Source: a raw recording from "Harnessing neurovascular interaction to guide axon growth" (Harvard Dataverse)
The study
The authors grow microvessels from human brain endothelial cells (hCMEC/D3, unlabelled) and GFP-labelled human brain pericytes in a collagen/hyaluronan gel inside a microfluidic device, and study their alignment, barrier and relation to axons. No neurons or axons are described in this assay.

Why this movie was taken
It is one of several stage positions in one device, inferred to be a May 2017 pilot of the barrier assay, at about day 6. 4-kDa FITC-dextran is perfused through the gel, outside the vessels, at 3 µL/min by file name. Culture condition is unknown and no thrombin is stated. Grey is one 488 nm channel showing both GFP (bright cells) and dextran (diffuse); dye-excluding cells or lumens would look dark, but a field need not contain a lumen. One confocal plane, 1.24 µm/pixel, 76 frames about 40 s apart, joined across pauses after frames 46, 52, 60 and 68; 0 to 54 min. Filming began about 79 min into the session; perfusion onset is unrecorded. Contrast is fixed, gamma 0.7. The movie is not registered, so gel or focus drift can move cells or take them out of plane. Abrupt view changes at frames 23 and 24 and any horizontal seams are artefacts.

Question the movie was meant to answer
How is dextran fluorescence distributed in the gel and around the cells, and does it change over time?

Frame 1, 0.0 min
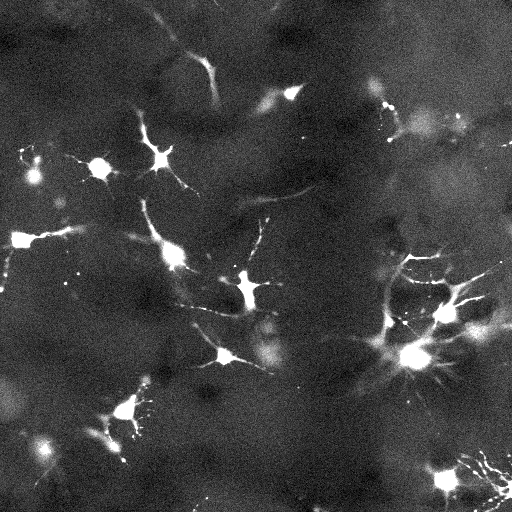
This is a soft collagen/hyaluronan gel in which human brain endothelial cells build microvessels and GFP-expressing pericytes extend processes through the matrix, in the body to contact and stabilise the vessel wall. A 4-kDa dextran is only a few nanometres across, so it should move easily through the gel's pores. Intact endothelium, sealed by tight junctions, should slow its entry into lumens. With dye supplied from the gel side, the assay asks whether it builds up around the cells and whether any enclosed space stays dark.

At the start, the pericytes are well spread and mostly solitary. Many have compact, GFP-filled bodies with several branched processes, as expected of cells probing and gripping a 3D matrix. Some processes are beaded, which could mean retraction, local stress or simply thin processes weaving through the plane. Two neighbouring cells interlace their arms around a darker space, but nothing here shows that a vessel lies within it.

The matrix carries only a weak, uneven haze, perhaps early or sparse dextran, though out-of-focus GFP and detector background share this channel. The vague dark patches could be unlabelled endothelial cells or lumens excluding dye, but none has a clear wall. Dextran delivery and barrier function therefore cannot yet be judged.

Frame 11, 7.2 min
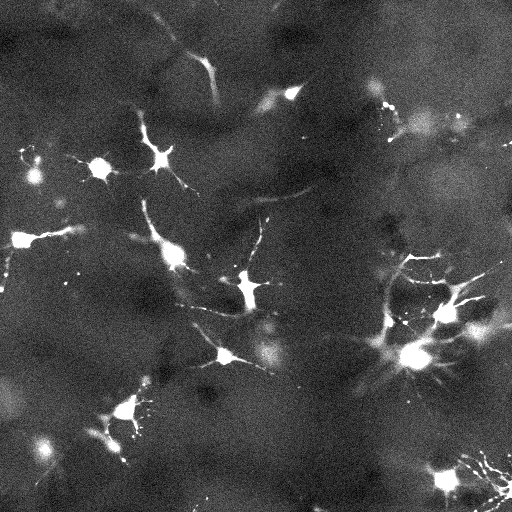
The matrix around the pericytes probably gains a little dextran over these seven minutes. The diffuse haze lifts slightly across most of the gel, without an advancing front, while several dark pockets stay put. The space enclosed by the two interlaced pericytes now stands out a little more against its surroundings. The rise is small, so a change in background or focus could still explain it.

The persistence of those pockets is informative. A 4-kDa dextran typically crosses tens of micrometres of open gel in seconds to a minute, so slow diffusion alone should not keep small patches dark this long. Unlabelled endothelial cells or closed lumens could exclude the dye, but so could dense matrix, and shading from above would look similar. No wall is resolved.

The pericytes stay anchored, keeping their bodies and main branches in place. The beaded processes neither shorten nor fragment clearly, which weakens the idea of rapid retraction; small changes in thin threads fit focus drift.

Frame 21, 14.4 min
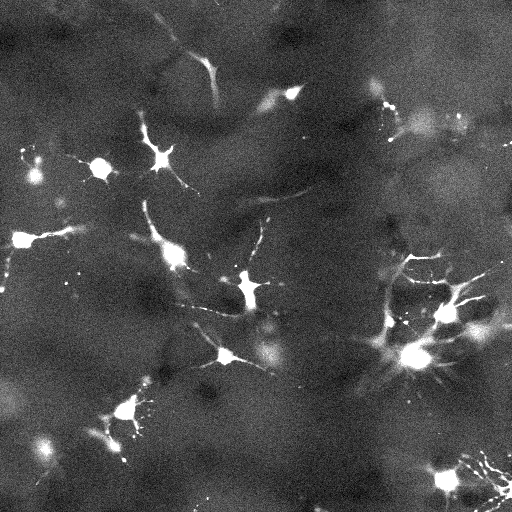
The dextran haze in the gel rises slightly again, gradually and with no advancing front, so the matrix is probably still loading slowly as the perfused supply changes. A detector or focus change remains possible.

The uneven pattern barely changes as it brightens. The broad dim zone between the left-hand cells and the interlaced pair persists, although a 4-kDa dextran should even out over such distances within minutes. Shading from above, or material that excludes dye, therefore fits better than delayed diffusion.

Some dark areas are elongated, curved tracks, and thin pericyte processes run beside two of them. Pericytes lying along unlabelled vessels would look like this, but no wall is resolved, so this is only a guess. The space between the interlaced pair also stays dark.

The pericytes hold their positions and main branches. Fine threads fade on some cells, including the one bridging two neighbours on the left, while another process near the top sharpens. That mix suggests focus drift rather than coordinated retraction.

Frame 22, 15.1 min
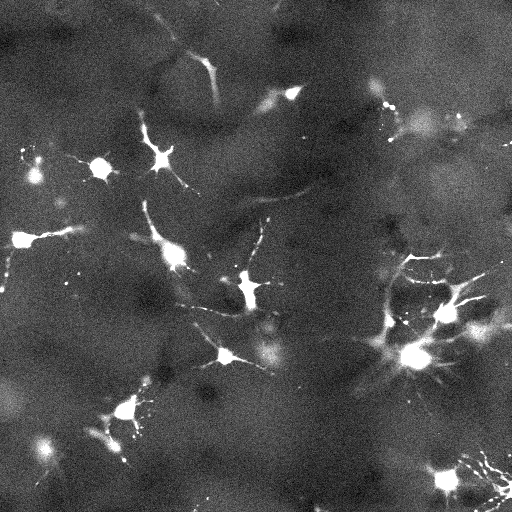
The dextran signal in the gel steps up by about 3 to 4% over these roughly 40 seconds, almost everywhere at once. That is somewhat more than the usual change between frames, but it continues the same slow rise. No front crosses the field, so a small change in dye supply or depth, or in illumination, could each explain it.

The dark space between the interlaced pericytes keeps its outline. A 4-kDa dextran can spread through many tens of micrometres of open gel in this time, so the gap is probably not simply waiting to fill. Unlabelled cells, a closed lumen, dense matrix or shading could each keep it dim, and this frame does not separate them.

The pair's arms stay spread, and the beads on their thin bridging process keep their positions, with no sign of transport along it or of retraction. Slight differences in the faintest threads fit noise or a small focus shift. The cells probably remain anchored to the matrix, remodelling too slowly to see here.

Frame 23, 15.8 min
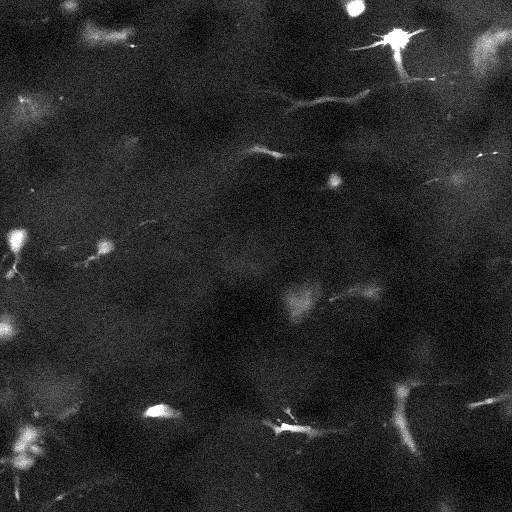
These are almost certainly different pericytes in another part or depth of the gel, so nothing here reports a response by the cells followed so far. The interlaced pair and every other familiar cell are gone within about 40 seconds, far too fast for pericytes anchored in a 3D matrix to migrate or retract, and a known view jump falls here.

The matrix around these cells is darker, but that cannot be read as dextran washing out. Local dye supply, depth and out-of-focus GFP could all differ between views.

The new cells vary in form. One extends short spikes and a longer branched process from a compact body, while several others are slender and elongated. Pericytes stretched along vessels can look like this, but so can cells following matrix fibres or processes cut by the plane, and no dark lumen with a clear wall runs beside them.

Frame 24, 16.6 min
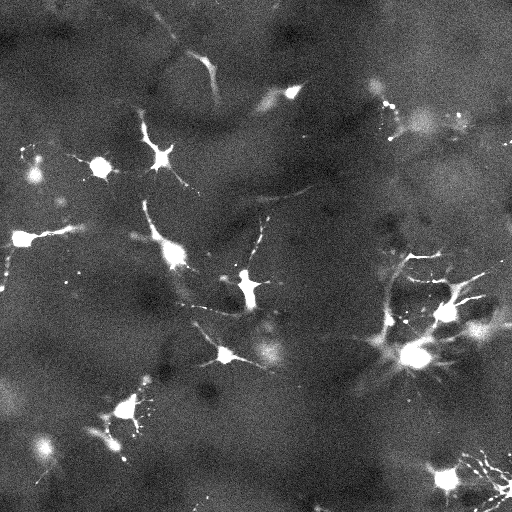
The original pericytes are back, so the previous frame was a one-frame excursion to another place or depth. The interlaced pair again spreads its arms around a shared space, and the two neighbours on the left are still joined by a faint thread. These cells evidently stayed anchored in the matrix, with no sign of large-scale retraction or migration during the gap.

The matrix haze looks much stronger than in the other view, but that compares two parts of the gel. It is neither a burst of dextran arriving nor recovery from a washout, so only frames of this field can report loading.

The haze remains patchy. The dark space between the pair persists, and several small, rounded dark spots lie in the matrix below the central cells. Unlabelled endothelial cells or lumens cut across could exclude dye this way, but dense gel or shading remains possible, and no clear wall surrounds them.

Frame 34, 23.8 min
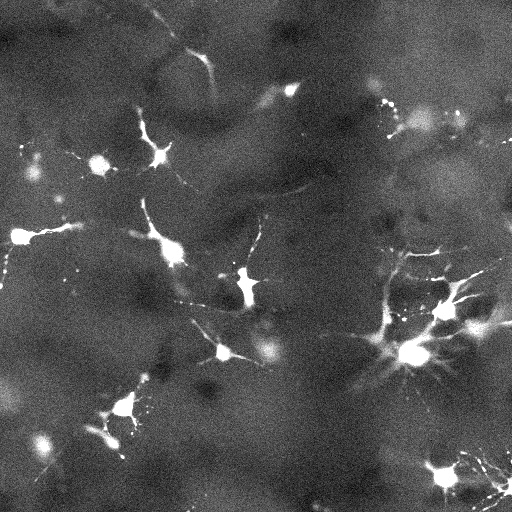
The gel goes on taking up dextran slowly: the matrix signal rises by roughly 9% over these seven minutes, little different from the pace before, and no front crosses the field. Continued perfusion would load a gel this way, though out-of-focus GFP and small depth or detector changes share the channel.

The dark space between the interlaced pericytes and the pockets below the central cells stay darker than their surroundings, but most of their interiors brighten roughly in step with the gel. Light from dyed gel above and below would do that, as would shading over dye-bearing gel or slow dye entry. Their persistence still suits unlabelled cells, lumens or dense matrix, but no vessel wall is resolved.

The pericytes keep their anchorage and main branches. The rounded cell on the left loses brightness and its neighbour's lower process fades abruptly at about 22.3 min, while a small nearby spot and other fine processes sharpen, and the dimming then partly reverses. All the cells also shift together by a few micrometres at that moment. The plane or gel therefore moved; this does not indicate GFP leaking from a dying cell or retraction.

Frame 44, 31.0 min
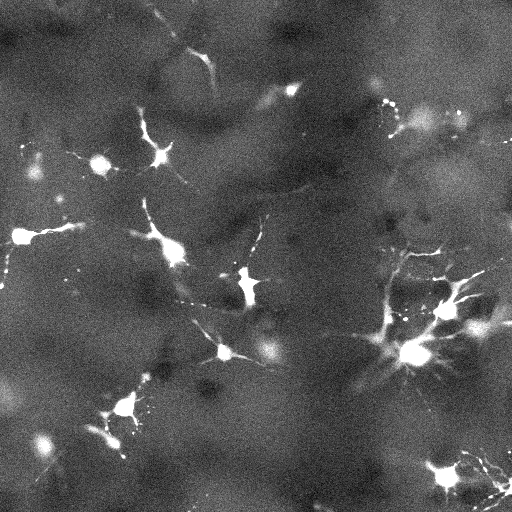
Dextran is still loading into the gel: the matrix signal rises by another 9% or so over these seven minutes, most strongly around the left-hand pericytes. The supply and removal of dye have not yet come into balance.

The elongated dark tracks in the central gel look slightly more distinct, while the rounded pockets and the space between the interlaced pericytes remain darker than the gel around them. Their interiors mostly brighten a little too, so their ratio to the surrounding matrix changes little. Excluding cells or lumens overlain by glowing gel could give this, as could shading or slow leakage. Without a resolved endothelial wall, the persistent contrast is not evidence of an intact barrier.

The pericytes keep their bodies and main branches. The interlaced pair's upper arm loses its faint outer stretch, leaving a spot near the old tip, and the lower cell's fan of fine processes dims. A thread in the lower-right cell's arbor sharpens meanwhile, so a small focus shift is likelier than coordinated retraction, though local withdrawal of that one arm remains possible.

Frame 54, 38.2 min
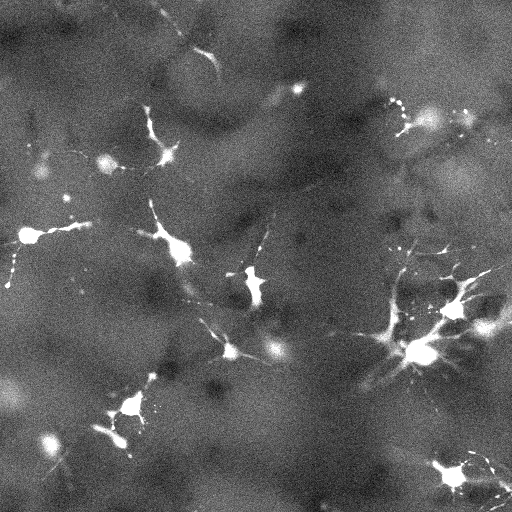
The gel takes up dextran a little faster than before, its signal rising by about 15% over these seven minutes, with the largest gain around the left-hand pericytes. The pericytes hold position until about 36.7 min, and then all are displaced together by about 7 µm in the same direction by 38.2 min. Independent migration would not move anchored cells in unison, so the gel or stage probably moved across the recording pause that falls here.

The depth changed too. The rounded cell on the left dims while the small spot below it brightens, and the thread joining it to its neighbour reappears as that neighbour's lower process fades. In the interlaced pair, the upper crossbar dims while another branch tip shows beside it. This weakens the local withdrawal I left open, since these processes are passing in and out of the plane.

The rounded pockets, central tracks and spaces within the pair move with the cells and stay darker than the gel, so they belong to the sample rather than to fixed shading in the optics. Unlabelled cells, lumens or dense matrix remain possible, as does shading by cells above, with no endothelial wall resolved.

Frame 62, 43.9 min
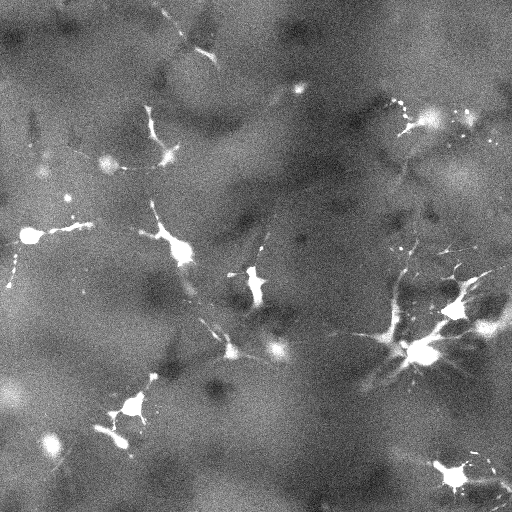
Dextran now enters the gel much faster, and it comes from one side. Signal in the matrix rises by about a third overall in under six minutes, but by nearly half around the left-hand pericytes and only about a sixth near the upper-right cells. This broad gradient of brightening is what a spreading dye front without a sharp edge would produce. A uniform rise in detector gain would lift the whole field by the same fraction. The less saturated rounded cell on the left does not brighten with the gel, which also favours added dye, though a depth change could contribute.

The rounded pockets below the central cells and the curved tracks stay darker than the brightening gel and stand out more clearly to the eye. Their interiors brighten in nearly the same proportion, so this is not clean exclusion. Light from dyed gel above or below unlabelled cells or lumens could do it, as could dense matrix, shading or dye entry, and no endothelial wall is resolved.

The pericytes keep their bodies and main arms. By 43.9 min, beads beside the lower-left cell have faded while a thin process below the upper-right cell has sharpened, probably a focus shift rather than retraction.

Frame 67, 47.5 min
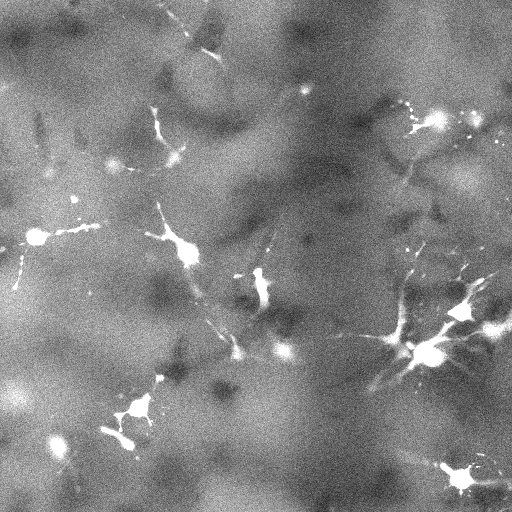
Dextran loading speeds up and spreads across the field. The matrix around the left-hand pericytes keeps brightening, the gel around the central cells now gains about a third in under four minutes, and the far gel beside the upper-right cells still lags. The order suggests a broad front passing from the left-hand cells toward the interlaced pair, probably carried partly by flow through the gel. The broad dim zone beside the interlaced pair brightens in proportion to the gel around it, so dye probably reaches it and it is more likely shaded than sealed off.

Against this brighter matrix, several dim structures are easier to see: a sharp-edged pocket beside the topmost pericyte process, the curved track below it, and a bent track under the upper-right cell, crossed by a thin process. Endothelial cells or lumens could look like this. Signal inside them also climbs, however, roughly in step with their surroundings, so the persistent contrast does not rule out leakage. Dense matrix or shading would behave alike, and no wall is resolved.

The pericytes stay anchored. All shift together one way at 46.1 min, return, then shift the other way by 47.5 min, so the gel or stage moved. The pair's finest tips fade as the upper-right cell's lower process sharpens, which fits a depth change rather than retraction.

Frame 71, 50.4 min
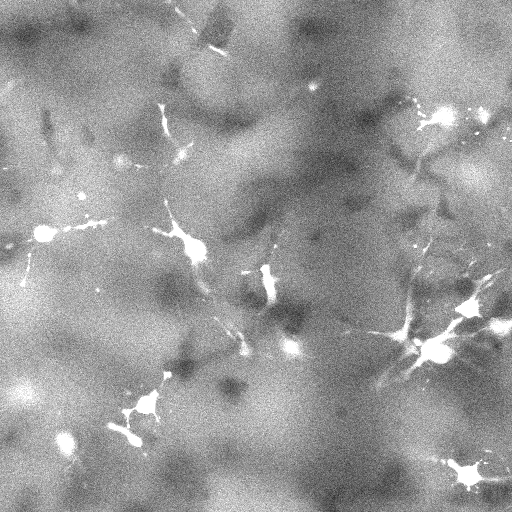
Dextran now arrives mainly at the far side of the field. The gel beside the upper-right pericytes brightens by well over a third in three minutes, while the matrix around the left-hand cells, which rose first, gains only about a sixth. The dim zone near the interlaced pair strengthens too. A broad dye front moving past the cells would give this reversal of rates, which a simple change in detector gain would not.

The dim structures remain darker than the gel. The sharp-edged pocket by the topmost process keeps its relative contrast. The rounded spaces within the pair have brightened faster than their surroundings, so light from dyed gel in nearby planes or dye itself is reaching them. The faint dark track from the pocket near the lower-left cell to a central pericyte is now clearer. An elongated endothelial cell or small vessel touched by a pericyte could look like this, but a matrix cleft could too, and no wall is resolved.

The pericytes keep their bodies and main arms. They shift together, so the gel or stage moved, and the slight fading of the pair's lower processes fits a depth change better than retraction.

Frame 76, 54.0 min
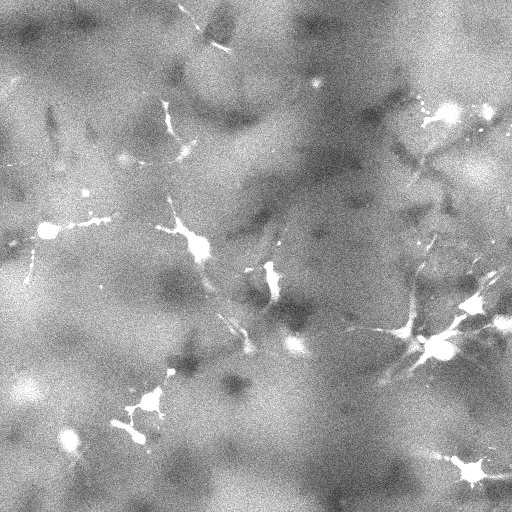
Dextran loading is nearly complete on the side where it began and is finishing on the other. The matrix around the left-hand pericytes barely changes over these 3.6 minutes, while the gel beside the upper-right cells still gains roughly 7 to 10%, most of it by about 52 min. The field therefore approaches a common plateau, as expected once a dye front has passed, though the recording ends too soon to show that it is stable.

The rounded pockets and the dark track to the central pericyte persist. Their contrast with the gel barely changes, although their interiors are much brighter than at the start. Unlabelled endothelial cells or closed lumens could lie there beneath glowing gel, but dense matrix or local shading could do the same, and leakage cannot be excluded. With no resolved wall or marked lumen, the movie cannot measure barrier function.

The pocket by the topmost process keeps its shape, with the process still against its base. Beads around the upper-right pericyte fade a little, which fits a small depth shift better than retraction. All the pericytes also move together, again indicating gel or stage motion, and keep their main branches, remaining anchored to the end.

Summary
GFP-expressing pericytes grip a collagen/hyaluronan gel while small dextran, supplied from the gel side, moves through its pores. The gel loads throughout, with no early plateau. Its signal rises slowly from 0 to about 38 min, roughly 10 to 15% every seven minutes, then steeply until about 52 min, ending about four times its starting level. The steep rise is a broad front passing from the left-hand cells toward the interlaced pair. Its midpoint reaches the near edge at about 45 min and the far edge at about 48 min, roughly 0.15 mm per minute. Free diffusion over this distance (about 150 µm²/s for 4-kDa dextran in water [PMC3821608]) would take more than ten minutes, so flow probably helps carry the dye.

The pericytes kept their bodies and some main arms. Many fine processes, including much of the interlaced pair's crossbars, were gone from view by the end, while other processes sharpened. Cells also shifted together, as did those in neighbouring fields, so changing depth and gel or stage motion explain most of this, although local retraction cannot be excluded. The view at 15.8 min was of different cells, from a neighbouring position.

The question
The movie answers this largely for the gel and poorly for the vessels. Diffuse signal fills most of the matrix, unevenly, and increases throughout. Dextran arrival is the likeliest cause: the side-to-side delay, and different arrival times in neighbouring fields of the device, rule out a simple detector change as the whole explanation. The pockets below the central cells and beside the topmost process stay darker than the gel, but their interiors brighten nearly in proportion to it. Out-of-plane light, shading or dye entry could each raise them. In other work, hCMEC/D3 monolayers let 4-kDa dextran through at about 7 µm per minute [PMC3623852]; at that rate a sealed 20-µm lumen would nearly fill within a few minutes. A lumen staying dark this long would need a tighter barrier or flushing, so solid cells, dense matrix or shading are at least as likely. With no resolved wall, the movie does not measure barrier function.

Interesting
1. Pericyte processes lie beside dark structures: the topmost process borders a pocket, and a dark track joins another pocket to a central cell. This could be contact with endothelial cells or vessels. Confidence is low, because matrix gaps or chance would look alike. An endothelial stain such as CD31, with z-stacks, would test it.

2. The beaded process below a left-hand cell persists throughout without clear fragmentation. Its beads could be stable varicosities, or a thin process weaving through the plane. I am fairly confident that it persists, but not of its cause. Fast z-stacks with a membrane marker and a viability dye would separate these from slow injury.

3. A dim band about 0.1 mm wide beside the interlaced pair keeps about two thirds of the field's mean signal as dye loads, and it drifts along with the cells. That constant proportion suggests something in the sample or device shading the light rather than gel that dye cannot enter, though uneven dye partitioning is possible. Confidence is moderate. A transmitted-light image, a z-stack and a cell-free gel would test this.

